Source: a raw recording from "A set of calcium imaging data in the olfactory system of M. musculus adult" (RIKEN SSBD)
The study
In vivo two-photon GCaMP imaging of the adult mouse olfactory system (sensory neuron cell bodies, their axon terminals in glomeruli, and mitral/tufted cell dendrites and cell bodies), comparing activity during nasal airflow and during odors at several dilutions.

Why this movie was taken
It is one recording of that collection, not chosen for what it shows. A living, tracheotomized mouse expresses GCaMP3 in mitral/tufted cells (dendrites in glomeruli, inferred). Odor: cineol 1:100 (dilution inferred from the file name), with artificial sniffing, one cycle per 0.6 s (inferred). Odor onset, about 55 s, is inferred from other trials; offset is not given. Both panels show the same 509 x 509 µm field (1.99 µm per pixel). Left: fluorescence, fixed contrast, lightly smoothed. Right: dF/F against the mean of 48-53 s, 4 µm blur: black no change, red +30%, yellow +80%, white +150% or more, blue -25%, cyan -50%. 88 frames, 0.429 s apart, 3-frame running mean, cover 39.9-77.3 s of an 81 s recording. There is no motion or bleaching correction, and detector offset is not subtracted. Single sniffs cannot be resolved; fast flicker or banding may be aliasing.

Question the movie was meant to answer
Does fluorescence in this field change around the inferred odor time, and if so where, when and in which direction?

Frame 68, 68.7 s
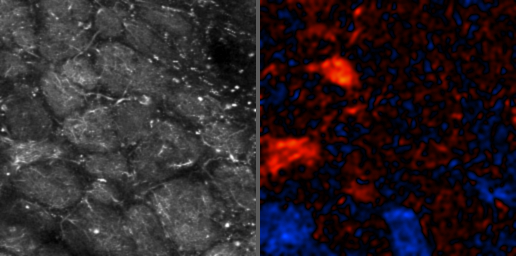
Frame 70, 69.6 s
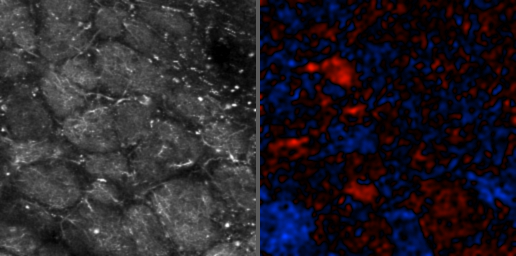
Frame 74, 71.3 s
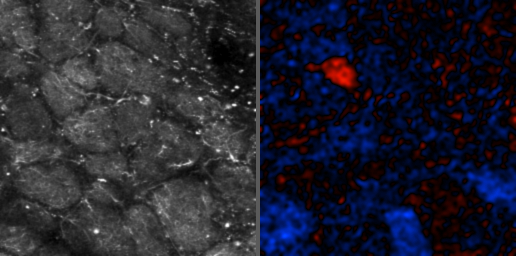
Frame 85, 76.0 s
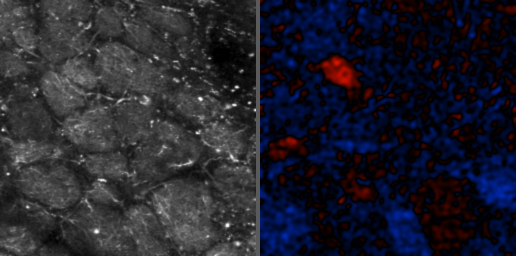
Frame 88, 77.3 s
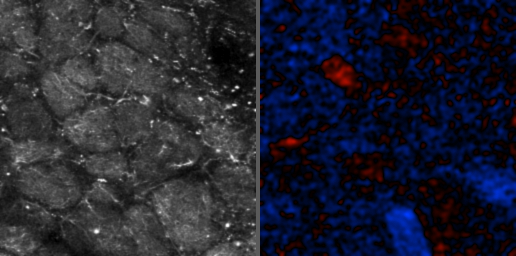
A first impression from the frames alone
Activity rises again after apparent odor offset and lasts over 9 s. Frames: this glomerulus lags the shared fall, bottoms near 16% at 70.0 s, climbs to about 26% at 72.1 s and is still about 14% up at 77.3 s, while formerly excited neighbours sit at or below reference. Passive calcium clearance cannot produce a rise. Inference: residual cineol on a high-affinity receptor, or recurrent tufted-cell excitation that outlasts input. The notes say it fell below 5% by about 73 s in the two other trials, so the state is variable, which suits a circuit mode better than fixed affinity.

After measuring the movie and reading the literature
One glomerulus stays active after cineole, one trial
In one of three repeated cineole trials, a small glomerulus in the mouse olfactory bulb stayed about a quarter brighter than before the odor for the nine seconds that were filmed after most of its neighbours had switched off, dipping and recovering on the way.

What is not tested comes first: there is no odor trace, sniff trace or sensory-terminal signal, and the one indirect test of lingering input was inconclusive. The cause is open.

The observation itself holds, in 1 glomerulus and 1 of 3 trials. When cineole-excited glomeruli fell together near 68 s, one small glomerulus in trial 7 dropped from 71% to 17% at 70.0 s, climbed to 29% by 72 s, dipped to about 20%, crested at 27% and was still 15% up when the excerpt ended. Pre-odor noise is about 1.1%. All four halves agree, as does a region drawn from another trial. Its late mean was 24.1%; 75 control regions of the same shape ranged from -15.0 to +2.0%. In trials 8 and 9 the same glomerulus was at 1.6% and 3.4%. Drift, running average and baseline choice cannot make a 9 s local elevation.

Three results narrow the first reader's claim. The rise is not unusual in size: control regions reach 12-15 points in the same trial. The field is not otherwise silent: a thin streak within the left glomerulus stays 11-18% up in all three trials and re-rises in trial 7 too. And the special feature of trial 7 begins before offset. Peaks match, but from 58 s this glomerulus runs 20-35 points above its other two trials, more than any control region on the plateau (23.8 against at most 13.1), and after a low of 10 points at 69-70 s stays about 20 above to the end. The after-activity therefore looks like a difference that arose during the odor.

Clearance alone is excluded by the rise and by the other trials. Extra mitral/tufted discharge outlasting the main input fits the localization, the early start and the unchanged plateaus elsewhere. Lingering cineole fits the late fall, seen in 3 of 3 trials and later than every responsive control region, and the persistent streak. The sniff-alias ripple at 0.66 Hz stays near its odor phase after offset in 3 of 3 trials, but 6 of 75 control regions do as well, it is no larger in trial 7, and it vanishes in the second half of trial 9. A gain or adaptation difference in trial 7 is also possible.

The record has no paper text and the parent paper was not found. The nearest paper opened shows mitral responses to artificial inhalation that outlast sensory input, on a far shorter scale; odor-triggered long mitral bursts are known in rats. A 2013 paper titled around an "odor afterimage" was not readable. This is one more case of a known kind, from a single event.

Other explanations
1. Residual cineole on a sensitive receptor, with sniffing continuing: about 33%. For: late fall in 3 of 3 trials; the left streak stays up in 3 of 3; a 0.66 Hz ripple, the alias of a 0.6 s sniff, persists after offset at 0.84-0.93% within 3-28 degrees of the odor phase, against at most 0.4% before odor. Against: the ripple is as strong in 6 of 75 control ROIs, no larger in trial 7, and 0.07% in the second half of trial 9; other glomeruli have unchanged plateaus in trial 7, so odor supply as a whole did not differ.
2. Spontaneous activity coinciding with the odor: about 12%. For: 12-16 point rises occur elsewhere without odor. Against: this glomerulus rose at most 2.4, 7.4 and 2.9 points in the pre-odor periods.
3. Slow calcium or indicator clearance as the whole account: under 3%; this glomerulus is at 0-3% by 72-73 s in trials 8 and 9, and the signal rises.
4. Drift, focus, bleaching, aliased breathing motion or processing: about 3%. Drift is at most 0.35 px and alike in all trials.
5. Other labelled cells, or release from inhibition: about 4%; not testable here.

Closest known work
Nearest opened: PMC6597857, passages read. Two-photon imaging with artificial inhalation in mouse; some mitral excitatory responses outlast those of any OSN input, with intrinsic bursts or external tufted drive suggested. Same: mitral activity outlasting input under artificial inhalation. Differs: far shorter time scale. Left as new: at least 9 s, one whole glomerulus, one trial in three.
PMC4254087, passages read: rat mitral bursts typically over 100 s, often triggered by odor, asynchronous among neighbours; single units, not a glomerular tuft.
PMC3610170, passages read: awake mice, apparent offset responses from sniff bursts and large trial variability; here sniffing is imposed.
PMC7073388, passages read: compares decay after odor between paired glomeruli, finds neither prolonged relative to the other.
PMC4585128, passages read: habituation after 30 s odor; no after-response in the passages.
Not readable: PMC3761593, Patterson et al. 2013, whose title, cited in PMC5719977, says odor representations "persist as an odor afterimage"; and PMC6772924, Carlson et al. 2000, long-lasting depolarizations in mitral cells. Both are leads by title only and could cover this.

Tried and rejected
Could processing make it? The 3-frame running mean smears neighbouring samples but the rise survives taking every third frame (20.8, 25.2, 29.2, then 21.2). A dip between samples could be deepened or blurred by it, but a 9 s elevation cannot be made. Single optical plane, no projection. The dF/F reference window could lift a region only if its baseline were low; this one is flat before odor. The excerpt stops at 77.3 s, so the end of the state is not seen. A 1 px shift changes F by at most 1.9% and no frames are duplicated. Puncta on the unresponsive side moved by at most 2% after offset in trial 7, but by 4-6% in trial 8, so they are an imperfect focus control.
Sniff aliasing for the late wave: expected at 0.66 Hz, wave about 0.25 Hz; other rhythms such as breathing movement could alias there and were not measured.
Sniff ripple as a test of residual odor: inconclusive.
"Neighbours are all silent": rejected because of the left streak.
"The rise is decisive": weakened. "Variability favours a circuit": weak, since gain or input can vary too.

